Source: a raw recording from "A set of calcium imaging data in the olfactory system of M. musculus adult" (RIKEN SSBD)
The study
The authors use in vivo two-photon GCaMP imaging at several levels of the adult mouse olfactory system (sensory neurons, their axon terminals, mitral/tufted cells) to compare activity during nasal airflow and during odors at several dilutions.

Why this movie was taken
It is one trial of an odor series, not chosen for what it shows, and may be uneventful. The mouse is living and tracheotomized, with artificial sniffing, one cycle per 0.6 s (inferred). GCaMP3 (brighter when calcium rises) reports mitral/tufted cells, inferred to be dendrites in glomeruli. Odor: beta-citronellol 1:100 (dilution from the file name). Stimulus times are not recorded; onset at about 55 s is inferred from sampled trials of the series, and offset is unknown. Both panels show the same 509 x 509 µm field, 1.99 µm per pixel. Left: gray fluorescence, fixed contrast. Right: dF/F against the 48-53 s mean (black no change, red +30%, yellow +80%, white +150% or more, blue -25%, cyan -50%). 88 frames, 0.429 s apart, 3-frame running mean, cover 39.9-77.3 s of an 81 s recording. No motion or bleaching correction; detector offset not subtracted. Single sniffs are not resolved; fast flicker or banding may be aliasing.

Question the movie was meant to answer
Does fluorescence in this field change around the inferred odor time compared with before, and if so where, when and in which direction?

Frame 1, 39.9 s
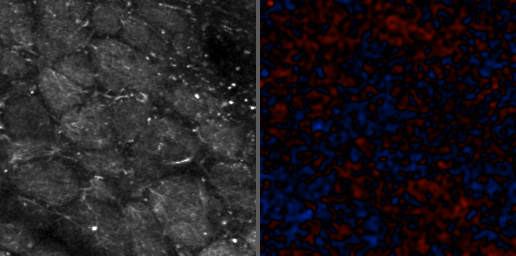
The dorsal olfactory bulb here is at rest before the odor, its mitral and tufted cells holding near-baseline calcium. These output neurons send apical dendrites into glomeruli, and GCaMP3 in the tufts probably fills the rounded, finely textured territories, roughly 60-120 µm across, that tile the field. The dark seams between them are probably periglomerular cell bodies, which lack the sensor; the bright threads and dots may be dendrite segments or other strongly labelled processes.

In the mouse, each glomerulus receives axons from sensory neurons expressing one odorant receptor. Their glutamate excites the tufts, while periglomerular and short-axon cells inhibit them, so an odor can raise calcium in some glomeruli and lower it in others. Airflow alone can also drive sensory neurons, so with artificial sniffing this baseline is not necessarily silence. Beta-citronellol, expected near 55 s, tests which glomeruli depart from it.

For now, dF/F is a weak mosaic of small rises and falls, and in the close-up none fills a whole glomerulus. Slightly higher signal toward the top and lower right, and lower signal at lower left, crosses glomerular borders, so it more likely reflects noise, slow drift or sniff aliasing than glomerulus-specific activity.

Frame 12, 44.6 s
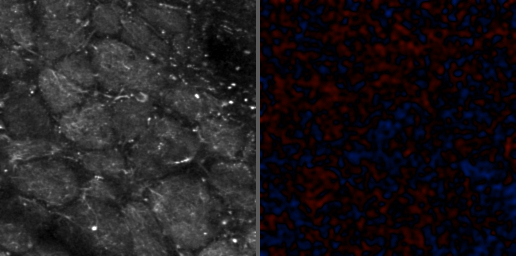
The output neurons already show brief, glomerulus-sized calcium fluctuations more than ten seconds before the inferred odor time. At 40.8-41.2 s signal rises across the lower left and bottom of the field, most in a narrow glomerulus there (about +8%), and a compact spot at upper right reaches about +15%. At about 42.5-42.9 s, the large oval glomerulus at lower left dims while its small neighbour brightens by about 9%, with a sharp boundary between them, and the big upper-central glomerulus is also slightly raised. Those two moments share averaged frames, so they count as roughly one observation. The oval glomerulus is weakly raised again by 43.8 s, so its fall was not lasting.

This corrects my reading of the baseline as mostly noise: some of it respects glomerular borders. Tufts in one glomerulus share receptor input and local inhibition, so they tend to rise and fall together. Airflow-driven input is a likely source, with opposite signs perhaps reflecting different sniff phases or inhibition. A sniff repeating every 0.6 s would alias to a period near 1.5 s and be mostly averaged away, so simple aliasing fits slower swings poorly. By 44.6 s only faint patches remain; an odor response must exceed these swings.

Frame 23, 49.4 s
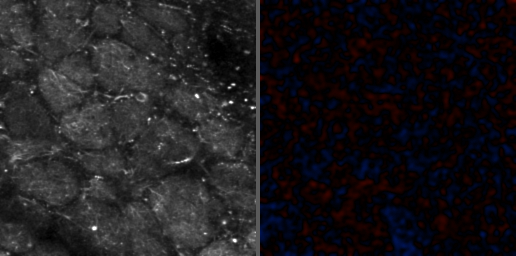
The output neurons are still in pre-odor baseline, and their glomeruli keep fluctuating weakly and out of step. At 45.5 s calcium signal rises along the lower left and bottom of the field, while the small glomerulus beside the large oval one falls. That small glomerulus stays low until about 47.6 s, longer than the frame averaging alone would explain, then is slightly raised at 48.5 s, when the dim central glomerulus also brightens briefly. By 49.4 s a narrow glomerulus at the bottom, inside the earlier raised region, has dipped.

The small glomerulus's repeated departure from its neighbours suggests its tufts follow their own input, probably airflow drive or inhibition at a different sniff phase, though aliasing remains possible. The broad bottom rise crosses borders, so tissue movement or scan-related sampling of the sniff cycle could contribute. Nothing persists, and the last moments lie within the reference window, which mutes their apparent change.

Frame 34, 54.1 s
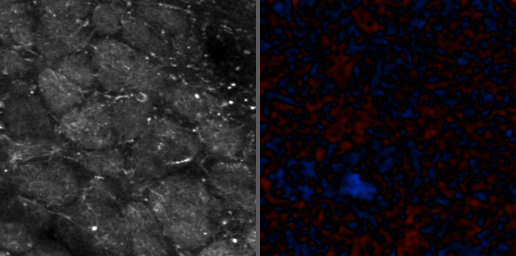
The tufts in the small glomerulus beside the large oval one now lose calcium signal more strongly than in any earlier baseline swing. This glomerulus is slightly raised at 51.9 s, slips just below its mean at 52.4 s, then is clearly low at 53.2 s and still low at 54.1 s, by about 10% overall and 15% at its lowest points. The drop stays mostly within its borders, while part of the oval neighbour is weakly lowered and the rest of the field only flickers. A weak general dimming at 53.2 s has gone by 54.1 s.

The same tufts dipped for about two seconds from 45.5 s, so this is probably another turn of their own fluctuation: less airflow-driven input or more local inhibition. Simple aliasing of a 0.6 s sniff should alternate faster than this, so it explains the fall poorly. The fall begins before the inferred 55 s onset, but that time is uncertain, so an early inhibitory odor response cannot be excluded. Persistence well past 55 s would favour it; no glomerulus yet shows clear excitation.

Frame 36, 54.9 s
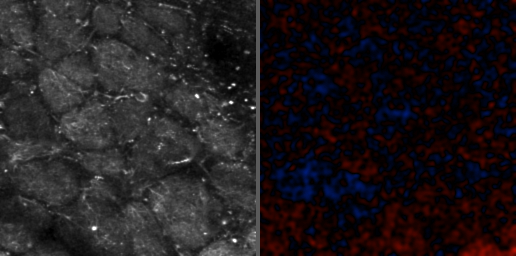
The tufts of the large oval glomerulus now join the fall, while their small neighbour begins to recover. The neighbour stays clearly low at 54.5 s, then weakens by 54.9 s, when most of the oval territory is modestly below baseline. Calcium signal rises below them from 54.5 s, first in patches, then along most of the lower field, strongest in the glomerulus at the lower right corner.

The same pairing, a small-glomerulus dip with a bottom rise, appeared at 45.5 s, which favours a recurring baseline pattern over an odor response. Airflow drive with local inhibition could produce it; the lower rise still crosses borders, so movement or aliased sniff sampling may contribute. The small glomerulus's recovery weakens the idea of a sustained inhibitory odor response there. The lower right corner is the best candidate for early excitation, but it must strengthen within glomerular borders to count as odor-driven.

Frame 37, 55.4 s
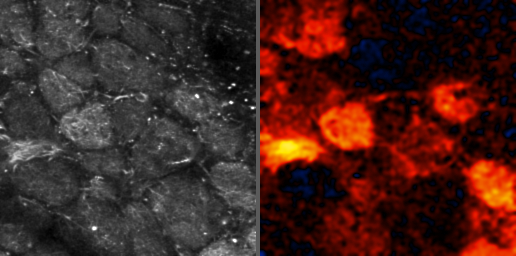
Beta-citronellol has probably reached the nose: within about one frame step, calcium rises steeply in the mitral/tufted dendrites of selected glomeruli. The fibrous territory at the left edge leads, at roughly +70-90%, and its strands brighten in raw fluorescence too. The round central glomerulus and one near the lower right edge reach about +40-45%, with weaker rises at upper left, right of centre and the lower right corner. These gains far exceed any baseline swing and mostly stop at glomerular borders, so drift or sniff aliasing cannot easily explain them. Frame averaging blurs the exact onset.

Sensory axons whose receptors bind the odor probably release glutamate here, depolarizing the tufts and admitting calcium. The left-edge territory may have the strongest input.

The small glomerulus beside the oval one flips from low to nearly +20%, so its earlier fall was not the start of a sustained odor inhibition. Part of the big upper-central glomerulus dips weakly, perhaps through lateral inhibition or less airflow drive. My lower-right-corner candidate strengthens to about +30%, but it was not the main responder. A round bottom glomerulus also begins to rise, to about +12%, so some of the bottom of the field joins the response.

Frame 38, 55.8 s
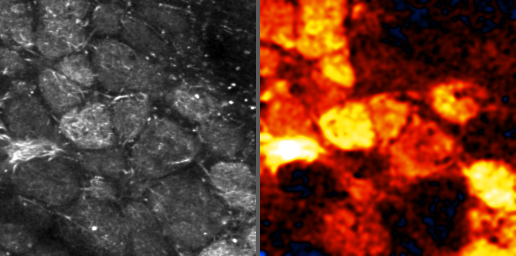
Beta-citronellol is recruiting a second set of glomeruli while the first responders keep climbing. Calcium in the left-edge tufts now passes +150% at their core, and the round central glomerulus reaches about +80-90%. Two of its neighbours, one just to its right and a small one above it, were near baseline one frame step ago and have jumped to roughly +50% and +80%. Both also brighten in raw fluorescence, so this is not merely a weak baseline being magnified by dF/F.

Frame averaging can turn an abrupt step into a ramp, which may explain much of the early group's growth, but not the later start of these two. Their sensory axons probably bind the odor less tightly and reach threshold later, or on the next sniff; slower excitation within the bulb is another possibility.

The big upper-central glomerulus has lost its dip and is slightly raised, weakening my lateral-inhibition reading. The large oval and a large lower-central glomerulus stay near baseline, so the response remains selective.

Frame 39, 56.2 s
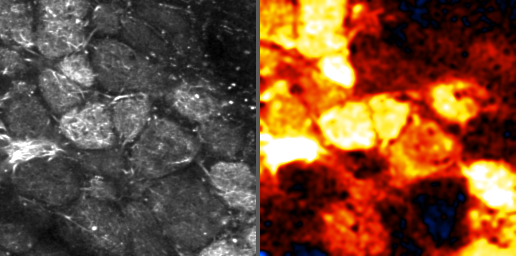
The late-recruited output neurons now catch up with, or overtake, the first responders. Calcium in the small glomerulus above the round central one doubles to around +140%, passing the central glomerulus at about +120%, while the right-hand neighbour roughly doubles its gain to about +100%. A late start followed by such a large rise weakens my suggestion that their axons simply bind the odor less tightly. Sniff timing, or slow amplification by excitatory circuits within the glomerulus, could also delay a strong response, although frame averaging inflates the apparent climb.

The lower right edge and upper-left glomeruli also keep rising, to about +140% and +115%, and the one right of centre gains too, so drive has not yet been visibly cut by adaptation. The left-edge territory is beyond the display ceiling and its course cannot be read. The round bottom glomerulus reaches about +35%, a weaker recruit.

The large lower-central glomerulus now falls slightly below baseline across its interior, by about 2%. Lateral inhibition from active neighbours is possible, but the dip is still within earlier baseline swings. The big upper-central glomerulus stays only weakly raised, keeping a sharp border with its strongly excited neighbours.

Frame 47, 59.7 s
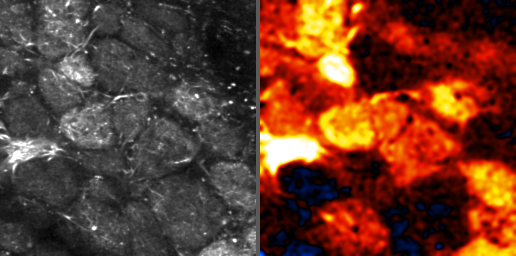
The output neurons have passed their early peak, and each glomerulus now follows its own time course. Calcium in the right-hand neighbour of the round central glomerulus peaks near 56.7 s at well above +100%, then falls to roughly +45%, fastest between about 57.5 and 58.4 s. The central and lower right edge glomeruli decline to about +70%, the glomerulus right of centre largely holds until 59.2 s before slipping, and the small one above the central glomerulus stays very high until about then. A shared odor offset or GCaMP3 decay alone would not easily produce such differences; receptor adaptation and local inhibition probably differ between glomeruli.

A previously quiet, elongated territory near the top begins a gradual rise around 57.5 s and reaches about +30%. In other mouse recordings some glomeruli receive slow, facilitating glutamate input [PMC8059884], so slow or weak drive could explain it, as could release from inhibition.

The small glomerulus beside the oval one peaks near +35% at 56.2 s and is almost back to baseline. The lower-central dip lasts about two seconds and stays at 2-4%; its narrow neighbour falls further, to about -6%, beyond its pre-odor range. Lateral inhibition could do this, but so could reduced sensory input, since mitral/tufted suppression nearly always came with less glutamate in other work [PMC8059884].

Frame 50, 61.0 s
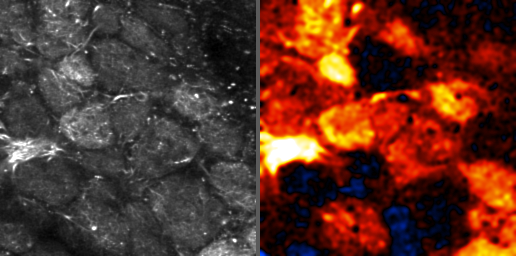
The output neurons are losing calcium in most excited glomeruli, but at different rates, so the odor response is fading unevenly rather than switching off. The small glomerulus above the round central one falls from around +140% to about +100%, and the central glomerulus's right-hand neighbour slips to roughly +25%. The glomerulus right of centre declines less, from about +67% to +55%, and the left-edge core stays at the display ceiling. Receptor adaptation and growing inhibition could produce this spread; in other mice, output-neuron responses adapted even while sensory input stayed relatively stable [PMC8474650].

Tufts in the elongated territory near the top move the other way, climbing from about +30% to +40%, so odor drive or local excitation is still building there. The big upper-central glomerulus, just below, loses its weak early rise and settles at baseline with only patches beneath it, which is too little to show inhibition. The narrow lower glomerulus dips again, to about -6%, while its large neighbour stays near baseline, and the small glomerulus beside the oval one passes below its mean. Such local differences argue against uniform bleaching.

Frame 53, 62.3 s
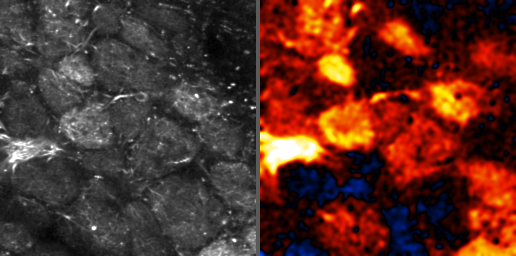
The output neurons have settled into an uneven plateau, with some glomeruli still fading, others holding and one still gaining. Calcium in the late-rising territory near the top grows from about +40% to +50%. The round central glomerulus holds near +55%, and the one right of centre edges up. The central glomerulus's right-hand neighbour and the upper-left tufts slip further, and the small glomerulus above the central one loses a little, to about +90%. A continuing rise in one place makes a general odor offset less likely, so odor is probably still present, with adaptation and local circuits shaping each time course. Delayed excitation or release from inhibition could explain the late riser.

The big upper-central glomerulus stays at or slightly above baseline, so it gives no case for sustained lateral inhibition. The oval glomerulus and its small neighbour dip more broadly at 62.3 s, within their baseline range. The narrow lower glomerulus stays at about -7%, below any pre-odor swing, which makes it the better candidate for reduced input or inhibition, although the change is small and slow drift is uncorrected.

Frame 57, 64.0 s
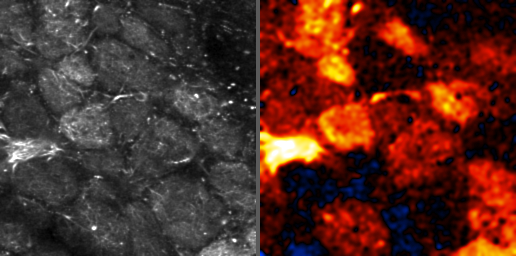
The output neurons are now losing calcium gradually in most excited glomeruli, so the uneven plateau was brief. The round central glomerulus slips from about +60-70% to +50%, the one right of centre and the small one above the central glomerulus lose a similar share, and the late riser near the top has stopped gaining and falls slightly. The central glomerulus's right-hand neighbour is nearly back to baseline, while the left-edge core stays near the display ceiling.

Over the same 1.7 s, the dips in the oval glomerulus and its small neighbour become shallower. Movement toward baseline from both directions suggests shared drive is weakening, through receptor adaptation or thinning odor, and also argues against bleaching, which would deepen the dips. An abrupt odor offset should probably produce a faster fall, and the upper-left and lower-right-corner tufts hold their level, so some odor drive probably continues.

Within the central glomerulus, the left rim outlasts the core, perhaps because its tufts receive uneven input or inhibition.

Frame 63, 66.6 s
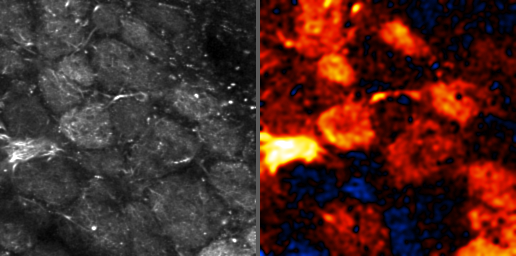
The output neurons keep losing calcium slowly, with the odor response still confined to the same glomeruli. Tufts in the small glomerulus above the round central one, the upper-left group and the glomerulus right of centre fade from roughly +50-70% to +35-55%, and the weak rise near the upper right margin is almost gone. The left-edge core stays very high, though its saturated area shrinks from about a third to a fifth of the territory. Such gradual, unequal loss fits receptor adaptation or thinning odor better than an abrupt offset, although slow decay of calcium and GCaMP3 contributes.

The dips deepen again around 65.3-66.1 s, so my claim that both directions were converging on baseline, and its argument against bleaching, no longer holds. The small neighbour of the oval glomerulus is the lowest, at about -10%, while the oval itself stays within a few percent of baseline. The same small glomerulus fell this far before the odor, so its persistence is as well explained by its own fluctuation as by odor-driven inhibition; drift or a small focus shift remains possible.

The central glomerulus's left rim still outlasts its core, supporting uneven drive among its tufts.

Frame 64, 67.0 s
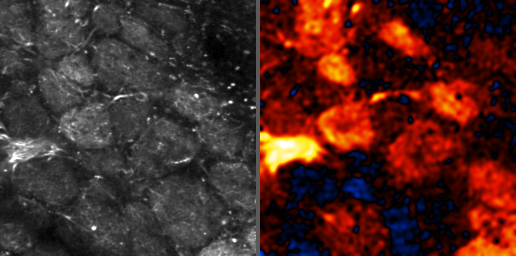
The output neurons barely change over this single frame step: the excited glomeruli keep their borders and the slow loss of calcium continues. The left-edge tufts remain the most active, with slightly less of their core at the display ceiling. The round central glomerulus weakens slightly in both core and rim, and its rim stays well above its core along the lower edge as well as the left, at about +45% against +25%, so the sparing I described is not confined to the left. Because these frames share most of their averaged data, this is continuation rather than a separate event.

A thin process along the upper edge of the central glomerulus's right-hand neighbour stays strongly raised, although that glomerulus is near baseline. It may be a dendrite of a neuron driven through another glomerulus, but the lowered signal beside it means a small tissue shift could also contribute.

The dips below the left-edge territory and in the narrow lower glomerulus persist without spreading, leaving inhibition and drift unresolved.

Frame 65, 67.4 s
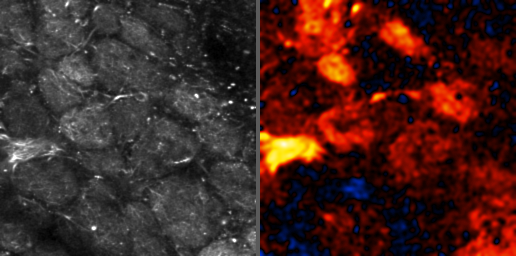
The output neurons in several glomeruli now lose calcium faster than the slow fade so far. Within one frame step, the left-edge tufts drop from about +120% to +90%, those in the round central glomerulus from about +35% to +20%, and those at the lower right edge roughly halve to about +15%. The lower right corner, the round bottom glomerulus and the large glomerulus right of the central one also weaken, as does the thin process. The small glomerulus above the central one, the upper-left group and the elongated one near the top hardly change.

A near-synchronous fall in glomeruli far apart could mark a loss of odor drive, with the holdouts slower to decay or still excited. The left-edge fall lies outside the lower field where border-crossing swings occurred before the odor, and it is far larger than they were, so sniff aliasing explains it poorly. General dimming is unlikely, because the narrow lower glomerulus moves up toward baseline as its neighbours fall. Odor offset is thus more plausible than I allowed at 64.0 s, provided the fall persists.

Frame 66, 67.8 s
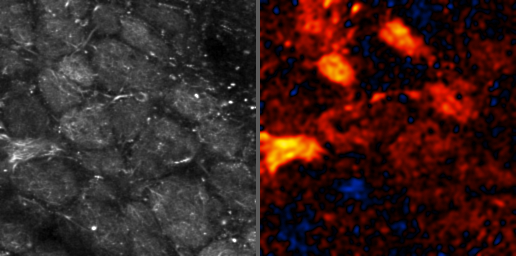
The output neurons keep losing calcium quickly, and the fall now includes the upper-left group, which had held until now. Tufts in the round central glomerulus drop to about +13%, their left and lower rim fading too, and the lower right corner and edge sink close to baseline. The left-edge territory falls further, to about +65%. This spread makes sniff aliasing a poor explanation and loss of odor drive likelier. Frame averaging can stretch one abrupt fall over three frames, so this step may belong to the same event as the last.

Tufts in the small glomerulus above the central one and the elongated one near the top still hold around +45-55%. The glomeruli that never responded do not dim, and some low patches near the bottom ease toward baseline, which argues against focus loss or bleaching. The holdouts may still receive odor drive, perhaps through higher-affinity receptors, or be sustained by excitation within the glomerulus. GCaMP3 decay alone would not easily spare only them.

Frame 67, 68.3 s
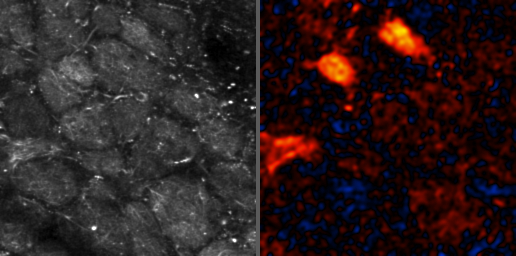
Most of the output neurons have now lost their odor-evoked calcium, probably because odor drive has ended or dropped sharply. The fall begun at 67.4 s has persisted and spread. The left-edge tufts drop from around +65% to about +25%, the glomerulus right of centre falls nearly to baseline, and the upper-left group keeps only traces. Frame averaging could stretch one abrupt loss across these three steps, so the true fall may be faster.

The round central glomerulus loses its spared rim and goes slightly below baseline, perhaps through lingering inhibition, though bleaching or baseline fluctuation could do this. The thin process fades with its excited neighbours, which favours a driven dendrite over the tissue shift I considered at 67.0 s.

Only the small glomerulus above the central one and the elongated one near the top stay high, within sharp borders; the first holds at about +50% and the second edges up to about +55%. Residual odor on high-affinity receptors or self-sustaining local excitation could maintain them. The large lower-central glomerulus, dipped earlier, is now raised by about 7%, slightly beyond its own pre-odor swings, possibly a rebound or a larger baseline fluctuation.

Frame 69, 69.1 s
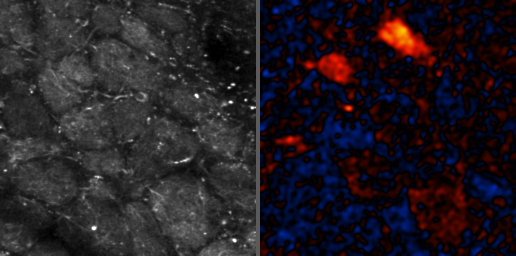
The output neurons are completing their loss of odor-evoked calcium, and the two holdouts now part ways. Tufts in the small glomerulus above the round central one fall steadily from about +50% to +25%, while the elongated one near the top, the late riser, stays near +50%. The small glomerulus therefore was delayed rather than self-sustaining. Slower odor clearance from its receptors could explain the delay, whereas the elongated one may still be driven by lingering input or local excitation.

The left-edge tufts lose most of their remaining signal by 68.7 s and keep only a few raised strands, so the odor drive has probably ended.

The round central glomerulus and the one at the lower right edge, both strongly excited earlier, now sit about 4-5% below baseline, which supports a post-odor undershoot through lingering inhibition or adapted sensory axons. The oval glomerulus and lower left also dim weakly, so drift or bleaching may contribute, although the large lower-central glomerulus stays slightly raised beside its lowered narrow neighbour, against uniform dimming.

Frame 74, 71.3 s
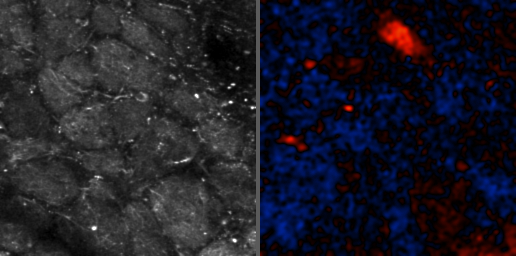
The last excited output neurons are now giving up their odor-evoked calcium. Tufts in the small glomerulus above the round central one fall from about +25% to +10% by 70.0 s, then linger a few percent above baseline. The elongated glomerulus near the top, which I thought might be self-sustaining, declines from around +50% to just under +30%, with its borders intact. Its decay is thus late and slow rather than absent; in other mice some glomeruli show glutamate input that returns slowly after odor offset [PMC8059884], and slow calcium and GCaMP3 decay probably contributes.

A few spots, including the left-edge strands and a dot above the central glomerulus, hardly fade. They may be persistently active processes, but a small tissue shift could mimic this at bright, thin structures.

The weak dimming now covers much of the left and middle field, so the central glomerulus's undershoot looks less specific than I suggested at 69.1 s, and drift or bleaching gains weight. The lower right edge glomerulus keeps a deeper undershoot, about -8%, while the adjacent corner rises slightly, so the dimming is not uniform and a post-odor loss of drive there remains likely.

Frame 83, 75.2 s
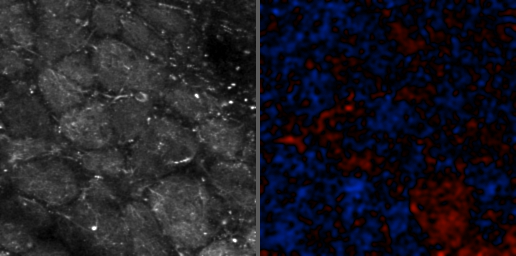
The output neurons are returning to weak, glomerulus-specific fluctuation as the last odor response ends. Tufts in the elongated glomerulus near the top fall from just under +30% to about +4%, so their activity was prolonged but not self-sustaining. The bright spots I thought hardly faded at 71.3 s also weaken, more slowly, which makes persistent activity there less likely.

Meanwhile the large lower-central glomerulus gains calcium slowly, from patchy and weak to about +7% across its territory, with a sharp border by 75.2 s. Because it dipped weakly during the odor, release from lateral inhibition could produce this rebound; however, an airflow-driven fluctuation could too.

The upper-central glomerulus and a territory just below the round central one rise briefly around 73.9-74.3 s and then subside, resembling the pre-odor swings, while the oval's small neighbour stays low, near -8%. A streak along the round central glomerulus's upper left rim emerges from about 74.7 s, so driven dendrites and a small tissue shift remain equally possible. These local rises show that general bleaching cannot be the whole story.

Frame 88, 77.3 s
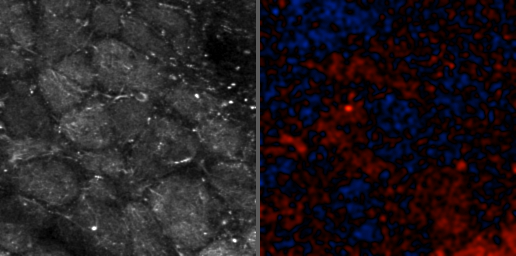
The output neurons have returned to weak fluctuation, and no glomerulus still carries a strong odor response. The elongated glomerulus near the top loses its last trace by 75.6 s. The large lower-central one reaches about +9% at 76.4 s, then eases to about +6%, so its rise is weak and may be either rebound or a baseline swing. The lower right corner fluctuates upward to about +12%, the largest rise left in the field.

Tufts of the round central glomerulus recover from their undershoot: the streak along the rim persists, and from 76.9 s a faint rise fills much of the territory. Its right-hand neighbour, also strongly excited earlier, stays slightly low, perhaps through lingering inhibition or adaptation. The lower left turns weakly positive at 77.3 s, so bleaching explains less of the late dimming than I allowed at 71.3 s. The dot on the rim and the left-edge strand persist, contrary to the weakening I noted at 75.2 s; active dendrites or a small tissue shift could explain them.

Overall, beta-citronellol probably drove strong, selective excitation from about 55.4 s, mostly lost by about 68.5 s; inhibition remains unproven.

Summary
Mitral and tufted cells carry the olfactory bulb's output. Their dendritic tufts in each glomerulus receive axons from sensory neurons that share one odorant receptor, while local interneurons inhibit them. From 39.9 to about 55 s the GCaMP3-labelled tufts showed only weak swings, about 10% or less, some respecting glomerular borders, probably from airflow drive. At 55.4 s calcium rose steeply in selected glomeruli, led by the left-edge territory, and more joined at 55.8 s. Time courses then diverged: the round central glomerulus's right-hand neighbour peaked near 56.7 s and was almost at baseline by 64 s, the left-edge territory stayed very high, and an elongated glomerulus near the top rose gradually from about 57.5 s to a plateau near +50% at 62 s. After a slow decline, most glomeruli lost their signal rapidly between 67.4 and 68.7 s, probably as odor drive ended. The small glomerulus above the central one faded next, and the elongated one last, by 75.6 s. Weak fluctuations remained at 77.3 s. Adaptation and local inhibition may explain the divergence, but neither was measured.

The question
The movie answers this clearly for increases and only partly for decreases. Between about 55 and 55.4 s, fluorescence rose far above the pre-odor swings in glomeruli at the left edge, centre, upper left, right of centre and lower right, with a weaker rise in a round bottom glomerulus. Frames at 55.4, 55.8 and 62.3 s show this, the rises mostly stopping at glomerular borders; frames at 67.4-68.7 s show the main loss. Decreases are weak. Those in the oval, its small neighbour and the lower-central glomerulus stay close to baseline swings; the narrow lower glomerulus stays near -5% for about ten seconds, slightly beyond its own, and the lower right edge undershoots to about -8% after the loss. Slow drift is uncorrected. A second beta-citronellol trial in this field repeats the onset time, the map, the late riser and this undershoot, which supports the odor as cause, but without recorded valve times or an air-only control it is not proof.

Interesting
1. The elongated glomerulus near the top began about two seconds after the first responders, took about two more to reach half its plateau, and outlasted them, similarly in the second trial. This could mean slow odor access to its receptors, delayed local excitation or release from inhibition; slow, facilitating glutamate input to some glomeruli is known from other mice [PMC8059884]. The timing is clear here; the cause is unknown. Imaging sensory axon terminals and tufts together would show where the delay arises.

2. Two adjacent glomeruli differed in persistence: the central one held its response for over ten seconds, while its right-hand neighbour peaked slightly higher and faded within about eight. Receptor adaptation or inhibition could differ between them; in other mice the bulb's output adapted while its input stayed relatively stable [PMC8474650]. I am confident of the difference, which the second trial repeats. Trials across dilutions, with inhibition blocked locally, would test the cause.

3. The large lower-central glomerulus dipped by 2-4% at about 56-59 s and rose to about +9% near 76 s. This may be lateral inhibition followed by rebound, but confidence is low: the second trial shows the small dip without a comparable late rise, and mitral/tufted suppression elsewhere usually accompanies reduced glutamate input [PMC8059884]. Motion-corrected, sniff-aligned averages of odor and air-only trials, imaged faster, would test it.

